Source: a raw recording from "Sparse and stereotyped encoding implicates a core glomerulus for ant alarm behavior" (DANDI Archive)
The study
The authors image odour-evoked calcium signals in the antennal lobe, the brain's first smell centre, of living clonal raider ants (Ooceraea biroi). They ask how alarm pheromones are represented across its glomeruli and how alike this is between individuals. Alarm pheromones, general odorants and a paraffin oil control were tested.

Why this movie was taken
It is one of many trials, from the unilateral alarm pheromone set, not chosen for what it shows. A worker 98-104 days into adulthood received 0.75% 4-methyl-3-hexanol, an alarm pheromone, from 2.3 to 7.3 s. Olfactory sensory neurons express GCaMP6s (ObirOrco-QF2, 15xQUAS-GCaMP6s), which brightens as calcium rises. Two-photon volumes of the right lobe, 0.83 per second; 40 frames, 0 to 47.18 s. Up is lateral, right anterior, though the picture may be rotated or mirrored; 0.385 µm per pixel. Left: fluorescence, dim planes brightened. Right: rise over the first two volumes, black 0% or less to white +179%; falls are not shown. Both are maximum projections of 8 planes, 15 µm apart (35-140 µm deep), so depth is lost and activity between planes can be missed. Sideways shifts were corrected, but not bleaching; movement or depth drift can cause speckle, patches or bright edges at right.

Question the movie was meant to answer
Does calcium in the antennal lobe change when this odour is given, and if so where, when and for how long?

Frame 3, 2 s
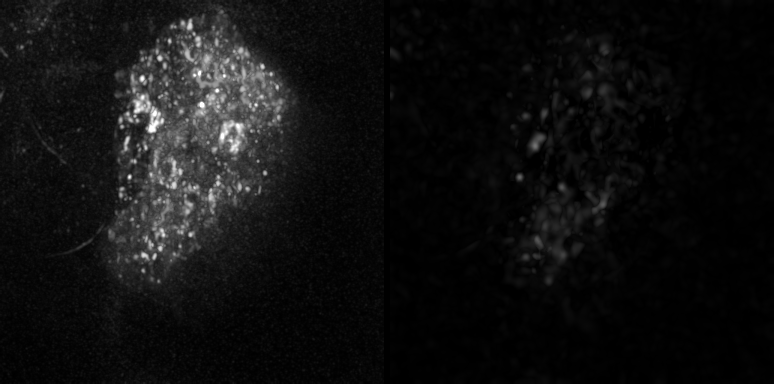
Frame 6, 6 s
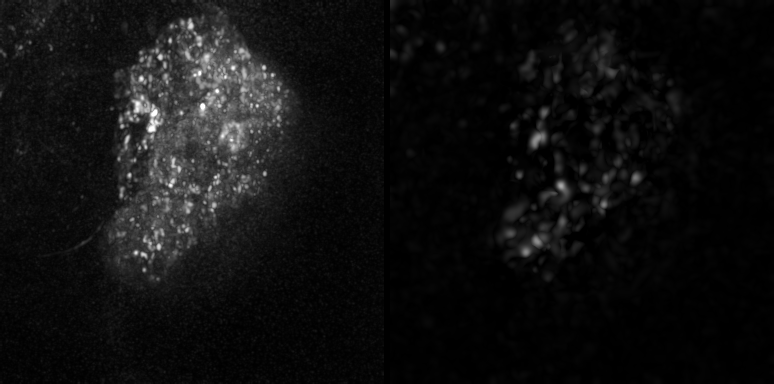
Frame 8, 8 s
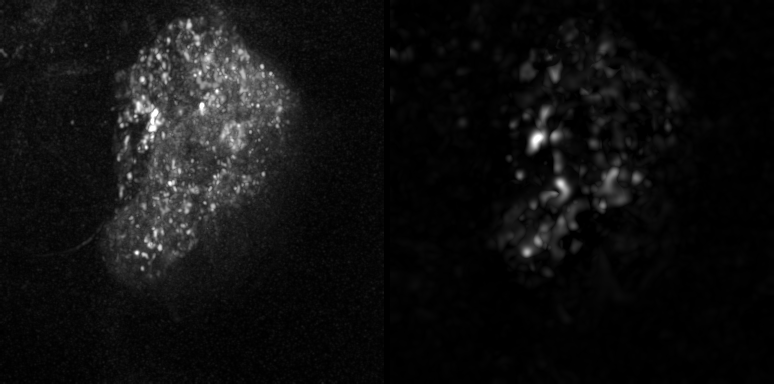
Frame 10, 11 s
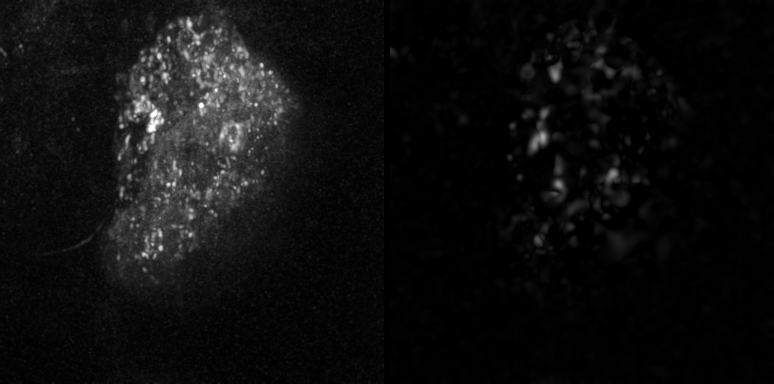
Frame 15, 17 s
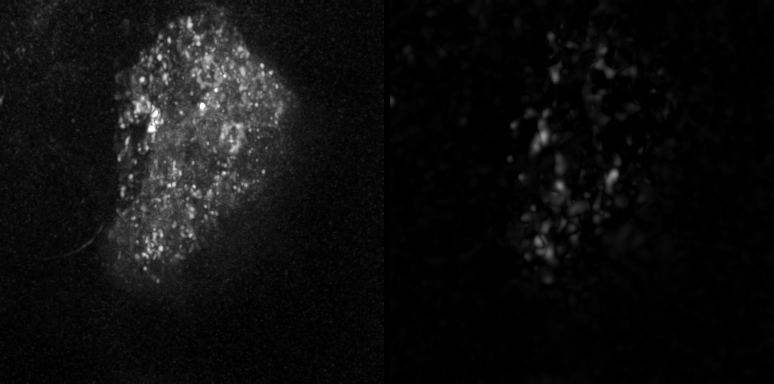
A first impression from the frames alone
A glomerulus-sized patch rises just after the odour and again at 13 s, when the tissue is near its starting position. Seen: a hook with a broad body appears at 8 s, weakens at 11-12 s, returns in the same shape at 13 s and leaves only a compact spot at 15 s. At 13 s the mid-lobe ring is distinct, as at 1 s, yet this patch is among the brightest sites. In the strong later swings (42, 45, 47 s) that shape does not return. Inference: pheromone-driven calcium in one glomerulus's sensory terminals is the best reading. The repeat trial in the notes supports it. The loss within one volume is fast for GCaMP6s, so movement probably shapes the time course.

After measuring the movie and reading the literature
Alarm scent lights one smell-centre spot after delay
In one ant, a small spot in the brain's first smell centre brightened around the end of the alarm-scent puff and faded over about 20 seconds in both trials examined, which fits an ordinary response to the scent, although no scent-free control could be opened and the brain was moving.

Alarm pheromones activate few glomeruli in this ant's antennal lobe. The first reader saw a hook-shaped patch medial to a bright ring at 8 s and again at 13 s, in a moving brain, and read it as pheromone-driven calcium in one glomerulus.

Two tests would settle this and cannot be run here: paraffin oil in the same ant, and tracing in single planes. The picture is the largest rise among 8 planes 15 um apart. Such a projection can turn depth movement into patches, can join two structures into one hook, and can make a faint part seem to vanish. 'One glomerulus' is therefore inferred.

What is seen is a core that rises from 29% to 71% between frames 7 and 8 while the lobe mean is 9-15%. It stays at 41-79% until 25 s. There are not two events. Only the faint body beside it flickers (26, 19, 7, 4, 21, 1% in frames 8-13). That is fast for GCaMP6s and suggests movement, yet body brightness did not follow similarity to the starting image (r -0.14), so its cause is untested.

The core is more than movement, as far as these data go. Only 1 of 79 bright spots has its time course. Compared with volumes equally similar to the start, it is brighter in 6 of 6 pairs with frames 3-6 and 3 of 3 with late frames. Both trials of this odour in this ant show it, with onset at frames 7-8 and peak at frame 12, displaced by about as much as the tissue. Of two other ants given this odour, one shows a strong compact response in a similar place and one does not pass the same test: 2 of 3 ants.

Some results count against a simple reading. Late, odour-free maps also agree between the two trials at this site (0.75, against 0.83 in the odour window), so repeated shape proves little; timing carries the argument. In the repeat and in the second ant, the core follows similarity to the start (0.73-0.84), so movement shapes those traces. Isopropanol gives a weaker delayed rise at or beside the site, but 9 of 71 spots do the same. Specificity for the pheromone is not shown.

Onset after the nominal odour end is no sign of an off response: the laboratory uses frames 1-5 as baseline and 9-14 as peak.

The nearest opened paper, PMC11265976, reports responses of this kind, and says the source study, not readable here, found them first. Nothing firm is new.

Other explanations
1. Movement or focus artefact alone, about 8%. For: similarity to the start falls to 0.31; late movement maps also agree between trials (0.75); core follows similarity in two other movies. Against: all similarity-matched pairs favour the odour window, 1 of 79 spots has the profile, and onset repeats in 2 of 2 trials. Similarity is one number, so equal similarity does not guarantee equal depth.
2. Air-flow or valve response rather than odour, about 7%. For: isopropanol gives an equally delayed, weaker rise at or beside the site, and no paraffin movie exists here. Against: the later methods describe checking each ant with paraffin oil for constant baseline (described for that study), and propionic acid in another ant lights a different site.
3. Response to odour offset, about 3%. For: half-maximum at 8.5 s, after the nominal end at 7.3 s. Against: that lag is the laboratory's usual window.
4. Two separate responses at 8 and 13 s, under 2%. Against: core stays at 56-62% between.
Bleaching cannot make a rise, but lowers late values: lobe brightness falls from 59 to 53 units, too little to explain 71% falling to 10-20%.

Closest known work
Nearest opened: PMC11265976. Same laboratory, species and indicator. It describes sparse alarm-pheromone responses in six focal glomeruli matched by position and shape, baseline frames 1-5, peak frames 9-14, and trials excluded for motion; captions of Figures 3 and 4 describe their time traces. Same: few glomeruli, late onset. Differs: focal pheromones are 4-methyl-3-heptanone and -heptanol; isopropanol at 48% excites five of six focal glomeruli, in young ants only. What is left as new: nothing firm.
PMC10334690: source paper, tried, not readable.
PMC9941220: opened; behaviour and chemistry, no antennal-lobe imaging passage found.
PMC2841603, PMC11377060: abstracts only; general-odour maps in Camponotus, and post-odour signals in honeybee projection neurons.

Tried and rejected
Left-panel brightness as an independent trace: uninformative, as the maximum projection hides dim structures (core 87 in frame 8, 90 in frame 12, 93 in frame 2). Template match in isopropanol: 0.45-0.73 (repeat template) and up to 0.80 (main template), straddling the mirrored maxima of 0.71-0.74. In isopropanol the step at the site (27) is below the lobe maximum (35), and the site trace follows the lobe mean (0.63); in rec_15997842 likewise 0.53, and in the repeat -0.49. Registration to other ants: r at most 0.38, so homology rests on eye. A looser matched-similarity test was replaced by pairs within 0.04. My first reading that depth movement gates the body was not borne out. First script failed on an import.

